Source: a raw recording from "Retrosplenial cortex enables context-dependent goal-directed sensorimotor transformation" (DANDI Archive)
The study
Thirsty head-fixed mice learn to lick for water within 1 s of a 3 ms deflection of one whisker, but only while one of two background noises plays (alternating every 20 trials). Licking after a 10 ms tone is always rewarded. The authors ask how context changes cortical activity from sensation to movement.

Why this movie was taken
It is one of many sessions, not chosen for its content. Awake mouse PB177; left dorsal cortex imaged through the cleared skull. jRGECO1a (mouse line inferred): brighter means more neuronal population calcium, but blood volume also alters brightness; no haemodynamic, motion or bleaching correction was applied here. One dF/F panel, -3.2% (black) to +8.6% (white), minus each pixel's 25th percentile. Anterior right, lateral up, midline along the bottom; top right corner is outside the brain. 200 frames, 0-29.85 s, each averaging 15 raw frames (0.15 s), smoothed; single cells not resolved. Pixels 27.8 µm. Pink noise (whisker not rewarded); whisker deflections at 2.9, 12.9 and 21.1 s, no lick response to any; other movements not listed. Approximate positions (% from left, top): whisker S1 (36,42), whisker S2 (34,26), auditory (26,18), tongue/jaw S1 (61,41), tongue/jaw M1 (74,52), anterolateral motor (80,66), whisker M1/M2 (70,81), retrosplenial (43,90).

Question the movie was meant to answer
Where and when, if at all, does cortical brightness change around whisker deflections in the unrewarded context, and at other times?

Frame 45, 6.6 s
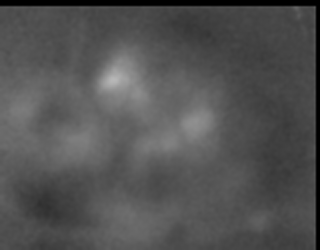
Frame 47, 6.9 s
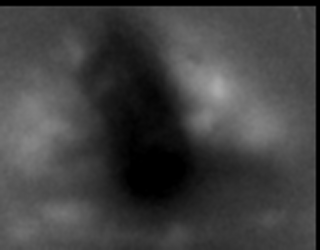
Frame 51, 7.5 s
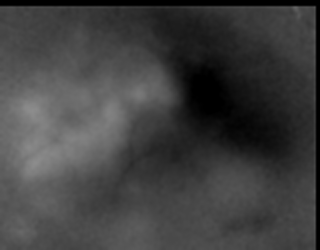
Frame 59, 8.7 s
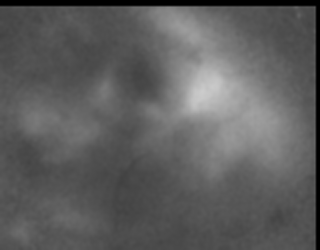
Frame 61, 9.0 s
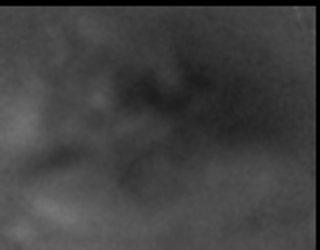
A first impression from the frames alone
Hollow rings of activity outline body maps while their cores stay dim. Seen: at 27.2 s a thin arc encloses whisker/face S1 and a second arched outline covers limb S1. A fainter outline is present near 5.1 s, and at 26.7 s an arc borders a dim hollow anterolateral to whisker S1. Note 18 mentions one ring, but not the second outline or the recurrence. Established: S1 body representations are separated by dysgranular cortex with different thalamic and callosal input. Inference: activity may sometimes occupy these border zones, or adjoining association cortex, rather than the map cores. A wave leaving the core, or a recently active core darkened by blood volume, could look the same.

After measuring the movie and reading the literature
Brief bright outlines around touch areas, cause unsettled
In one 30-second movie of a mouse brain, a bright outline around the whisker touch area appears at two moments (3 of 200 frames) and not in four other calcium movies, and it may be no more than neighbouring active patches happening to overlap.

The tests that would decide the reader's idea could not be run: there is no histology or sensory map to align the outlines with body-map borders, no blood-volume correction and no 10 ms frames. What can be said is narrower.

A bright outline around a dimmer part of whisker S1 is present in 3 of 200 frames, two events: 9.75 s and 27.15-27.30 s. An arch over limb S1 accompanies the second. The faint example at 5.1 s fails the same criterion, and the 26.7 s example is an open crescent. None of 1,000 frames in five other movies qualifies, although the shape was traced in this mouse and is therefore biased towards it. The traced rim exceeds the centre by 0.58-0.92%, far above pixel noise (about 0.03%) but below ongoing swings of about 2%.

Is this more than overlap of nearby active patches? The evidence is split. Three traced-outline frames against 0.7 (0-3) in phase-randomised copies is borderline, p=0.053. Circular rings are not in excess, but that detector barely scores the clearest frame. Template matches are in excess, 13 against 6.1, p=0.010; excluding the frames around the template leaves p=0.053-0.073, and most of those matches look like limb blobs rather than outlines. Ridges on the whisker/limb line are not in excess, whereas ridges 0.67 mm towards whisker S1 are, 13 against 4.9, p<1/400 in this movie, with weaker leanings in three of four other calcium movies. Planted patterns show that five or fewer repeats could be missed.

The zone called the core is not generally quiet: it varies more than the rim. The rim is not one unit, since its anterior part moves with the core and against the lower part, though its posterolateral and lower parts move together. I therefore favour changing overlap of patches, at about 60%, as an inference. A border zone, a wave and dimming by blood volume remain open; the centre did peak at 7.2% 1.65 s before the clearest outline and then fall.

Processing could contribute. Averaging 150 ms can merge patches active one after another, or a moving front, into one apparent outline; the clip-specific percentile baseline could change relative core and rim levels by a fixed map, but not their change between frames. Selecting a 30 s excerpt limits the count.

The nearest paper opened, PMC5938399, describes dysgranular axon targets beside the barrel field. It does not report activity outlines, and neither do the source-paper passages read. What is left is two brief events in one animal, without a known cause.

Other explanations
1. Selective activity of dysgranular/border cortex, about 15%. Required tests - histology or sensory maps for alignment, raw 10 ms frames, blood correction - could not be run. For: recurrent whisker-side ridge excess; dysgranular cortex lies medial to the barrel field. Against: the whisker/limb line itself is not in excess in 5 of 5 calcium movies and is 95-99% linearly predicted by its flanks; the residual of that site is a patch about 62 x 88 px (1.7 x 2.4 mm), not a strip; the excess line is 0.56-0.67 mm inside the whisker side and could be a row or patch of whisker S1; outlines absent in 0 of 5 other movies.
2. Wave or evolving activity leaving a core, about 15%. For: frames 180-185 change from filled patch to outline to spots. Against: no clean expansion is visible. Untested at 10 ms.
3. Core darkened by blood volume, about 8% as main cause. For: the centre was 7.2% at frame 171 and -1.6% at 176 before the outline at 182; rim-adjusted core correlates -0.28 with itself 2.4 s earlier (significance untested, largest of 9 lags). Against: correlation near zero at 0.6-1.2 s; no closed outline in one tdTomato movie, from another mouse with small signals there, so a weak control.
4. Motion, vessels, scaling or averaging artefact, about 2%. Clipping is 0.3% low, 0.05% high; no repeated frames; no outline in tdTomato. Temporal averaging is treated below in the full report.

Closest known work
Nearest: PMC5938399 (opened, passages): wS1 layer 2/3 axons project to the dysgranular zone surrounding, chiefly medial to, the barrel field. Same: a border zone next to whisker S1. Differs: anatomy only. Left as new: brief map-scale outlines in awake spontaneous calcium activity, 2 events in one movie, cause unknown.
PMC9243138 (opened, passages): barrel and dysgranular cortex respond differently; whisker signal shifts to dysgranular after nerve injury. Differs: evoked/injury, no outlines.
PMC5121329 (opened, passages): rings at single-barrel borders; rat, two-photon, evoked, much smaller scale.
PMC8385384 (opened, passages): flow outlines in spontaneous widefield activity; no S1 outlines in passages read.
PMC12119086 (opened, passages): blood-volume changes can match calcium signals in size.
PMC6021490, PMC11136495: not opened, abstract openings only.

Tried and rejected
First conclusion, that outlines are no commoner than chance, was too strong: re-tests with more surrogates and planted patterns and a traced-outline detector gave mixed results. Circular detector: weak on the elliptical target. Its surrogates and those in a check used independent phases per mode, which break delayed relations between modes; common-phase copies gave the same template null. Inverted rings: 25 dark vs 51 bright frames, not used because surrogates retain the mean image. Mean ridge maps: patchy, no consistent closed outline. Line scan was post hoc, corrected across 11 lines within each movie but not across movies. Band-site residual map reflects its seed partly by construction. Whisker-evoked maps: few trials and licking mixed in. One band run crashed and was repeated. Literature searches found no direct report.

